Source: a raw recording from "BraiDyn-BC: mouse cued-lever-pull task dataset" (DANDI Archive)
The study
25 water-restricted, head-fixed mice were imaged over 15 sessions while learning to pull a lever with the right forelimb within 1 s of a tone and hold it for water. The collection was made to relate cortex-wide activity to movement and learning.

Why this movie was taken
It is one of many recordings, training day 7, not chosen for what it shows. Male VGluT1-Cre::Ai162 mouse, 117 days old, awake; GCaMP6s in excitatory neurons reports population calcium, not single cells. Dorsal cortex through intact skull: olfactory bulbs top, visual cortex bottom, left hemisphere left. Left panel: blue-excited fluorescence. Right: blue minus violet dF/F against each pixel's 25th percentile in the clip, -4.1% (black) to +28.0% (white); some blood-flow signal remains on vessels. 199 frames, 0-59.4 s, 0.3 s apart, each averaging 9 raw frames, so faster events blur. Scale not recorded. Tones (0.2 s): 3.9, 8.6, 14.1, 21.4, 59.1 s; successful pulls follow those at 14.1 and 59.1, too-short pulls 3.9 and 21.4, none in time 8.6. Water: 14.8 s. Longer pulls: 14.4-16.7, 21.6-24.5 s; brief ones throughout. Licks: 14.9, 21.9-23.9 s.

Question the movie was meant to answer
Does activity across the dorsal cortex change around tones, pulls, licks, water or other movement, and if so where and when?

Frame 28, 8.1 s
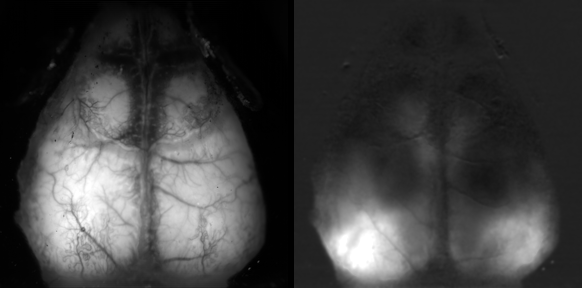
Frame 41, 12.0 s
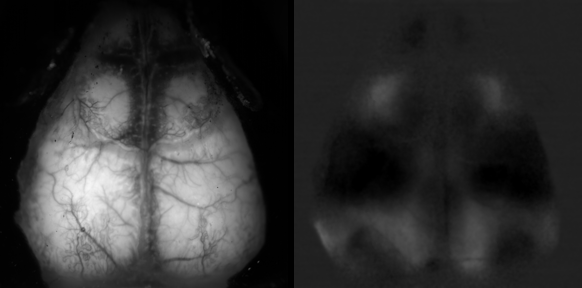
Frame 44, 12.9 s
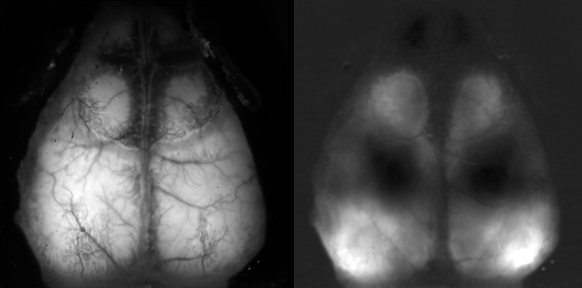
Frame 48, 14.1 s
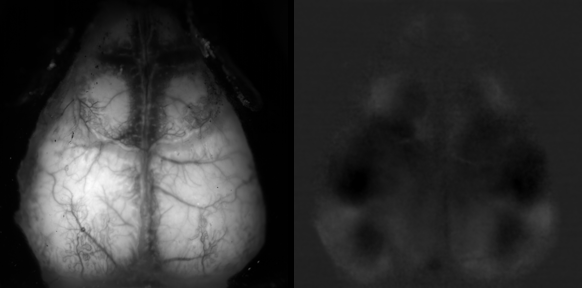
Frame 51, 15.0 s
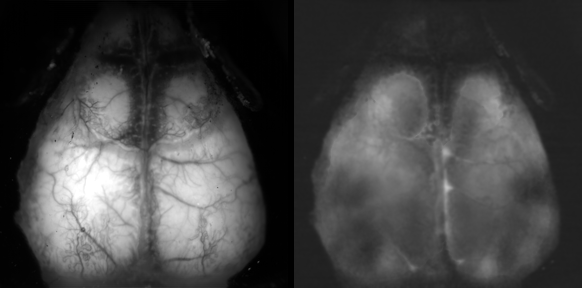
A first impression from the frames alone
Visual bursts and parietal troughs alternate, and the antagonism appears to run both ways. Seen: at 11.7, 12.9, 32.1 and 59.1 s visual cortex is strongly active while paired, sharply bounded parietal zones lie well below baseline. The reverse also occurs: at 0.0, 19.8, 37.2 and 55.8 s discrete paired spots in visual cortex sit at or below baseline while parietal cortex is active. The notes treat mostly the first direction. Parietal dips are inconsistent: at 8.1, 35.4 and 51.6 s the limb core is only near baseline, and at 9.9 s both regions are active. Inference: two networks may compete through thalamic gating or arousal, rather than visual bursts simply silencing parietal cortex. A residual blood signal of opposite sign could imitate part of this.

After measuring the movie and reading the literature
Visual and parietal cortex do not truly alternate
Some moments show a bright visual cortex beside a dim limb-and-body-touch cortex, but in none of six one-minute movies are the two areas opposed overall, and in only 4 of 50 visual bursts was the touch area in its lowest quarter at the burst's peak.

What cannot be tested comes first: eye and face video, full frame rate, the true violet channel, GFP control and silencing are not available, so mechanism (thalamic gating, arousal) is untested.

The single frames are mostly real. At 12.9 and 32.1 s visual cortex stood at 21% and 13% while the limb/trunk core stood at -1.3% and -2.5%. At 59.1 s the core is only at baseline, and of the four reverse frames two hold on the bilateral mean. Baseline is the 25th percentile, so lying below it is ordinary.

The alternation fails. The two regions have r = +0.26 in this clip, at the upper edge of chance, and +0.25 to +0.80 in five other movies: negative in 0 of 6 movies from 4 mice. No pixel is negatively correlated with visual cortex in the corrected signal. Discordant frames are no commoner than under time shifts (8 v 12.6; 2 v 13.3), while both-low frames exceed chance (22 v 12.3). Parietal cortex is in its lowest quarter at the peak of 2 of 10 bursts here and 4 of 50 overall. The measure can find opposition: -0.71 between parietal calcium and its violet signal, and negative values once 30% of the visual signal is subtracted. Weaker suppression could be hidden.

The dark parietal zones are mostly there before the burst. Parietal cortex is below its median at the foot of 8 of 10 bursts here and 43 of 50 overall, so the burst does not create the low.

Several results limit this reading. In this clip parietal cortex rises in 9 of 10 bursts, but no more than it does from equally low levels elsewhere (p .63). The low is deeper than equally low visual activity predicts in 3 of 6 movies, including this one, so a purely shared low is not enough. With a 2.1 s quiet run-in only 3 bursts remain here (p .08), so after-dips of earlier bursts are possible. Some other movies show negative correlation at 2-4 s lags. Removing the global mean gives strong opposition, -.86 here, but that step forces negative values (abstracts).

Processing contributes. Plain violet subtraction deepens or creates the dips at 12.9, 32.1 and 59.1 s; those at 11.7-12.0 and 58.2 s are in blue alone. Averaging to 0.3 s blurs order within a burst, and a one-minute excerpt holds 10 bursts.

Different drives fit the rest: parietal activity goes with body movement (r .70) more than visual activity does (.25), and the source paper ties somatosensory cortex to pulls and visual cortex to pupil. Nearest opened paper: PMC10592480. Only the low before visual bursts is left as a lead.

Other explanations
(1) Two networks competing both ways: needs negative correlation, excess discordant frames, and parietal falls at visual onset. None found. Weak suppression under shared drive remains possible; 8%.
(2) Visual burst silences parietal cortex: P falls in 1 of 10 main bursts (-2.9) and 3 of 50 clearly or slightly plus one flat in all; the low comes first. 3%.
(3) Parietal-specific low that precedes or permits a visual burst: fits point (a) above in 3 of 6 movies; could also be after-dips. 12%.
(4) Blood subtraction as whole cause: adds about 1.5-2% at 12.9, 32.1, 59.1 s but dips at 11.7-12.0 and 58.2 s are in blue alone. 10% as main cause, certain as partial contributor.
(5) Relative antagonism after removing the shared mean: partial r -.86 in main and negative in 5 of 6 movies (-.01 in rec_16130726), maps to -.91. Speaks for opposition at face value, but removing a global mean forces negative values, so it cannot decide. 7%.
Focus, drift or splicing: no duplicate frames, high saturation 0.02%, black clipping 1.2%, which slightly understates depth at 31.8-32.1 s. Motion not measured separately.

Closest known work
Nearest opened: PMC10592480 (keyword passages): wide-field neuronal imaging in awake mice; regional correlation changes with rest and locomotion; limb areas sustained and visual cortex transient at locomotion; spontaneous rest activity strong in frontal, lateral somatosensory and visual cortex. Same: regionally different spontaneous and movement activity. Differs: running mice, no burst-foot analysis in passages read. Left as new: only the low before visual bursts, unproven.
PMC5883328 (keyword passages): voltage imaging; arousal depolarises then hyperpolarises V1 and auditory cortex, only hyperpolarises barrel and secondary visual areas; limb cortex positive with running. Same: opposite-signed regional arousal effects already published. Differs: voltage; barrel, not limb/trunk.
PMC7758730 (keyword passages): 3-6 Hz fluctuations mainly global and linked to engagement; too fast for this clip.
PMC5489207, PMC3709423 (abstracts only): negative correlations after global signal regression.
PMC8660016 (abstract only): arousal and movement in POm and LP thalamus.

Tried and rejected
Lagged correlation to 3.6 s in main: lowest -0.03, no delayed alternation. Against: other movies reach -.43 (rec_16130726), -.31 (rec_16130862), -.26 (rec_16130756), -.20 (rec_16131001) at lags of 2-4 s; these may be rhythmic bouts or delayed opposition, not resolved. In rec_16130995 0.2% of blue-only pixels are negative with V (minimum -.32), none after correction. Barrel, forelimb, frontal, olfactory v V: +.50, +.21, +.33, +.16. My first reading that parietal cortex rises with the visual burst in main failed a matched test and is withdrawn. My ROIs were hand-placed without an atlas; body movement is a 2 s mean, so regression is coarse. Requested tests that cannot be run: 30 Hz, true violet channel, pupil/whisker/eye alignment, silencing, GFP control, all sessions. Two last searches refused for quota. 'Not real' refers to the alternation, not the frames.

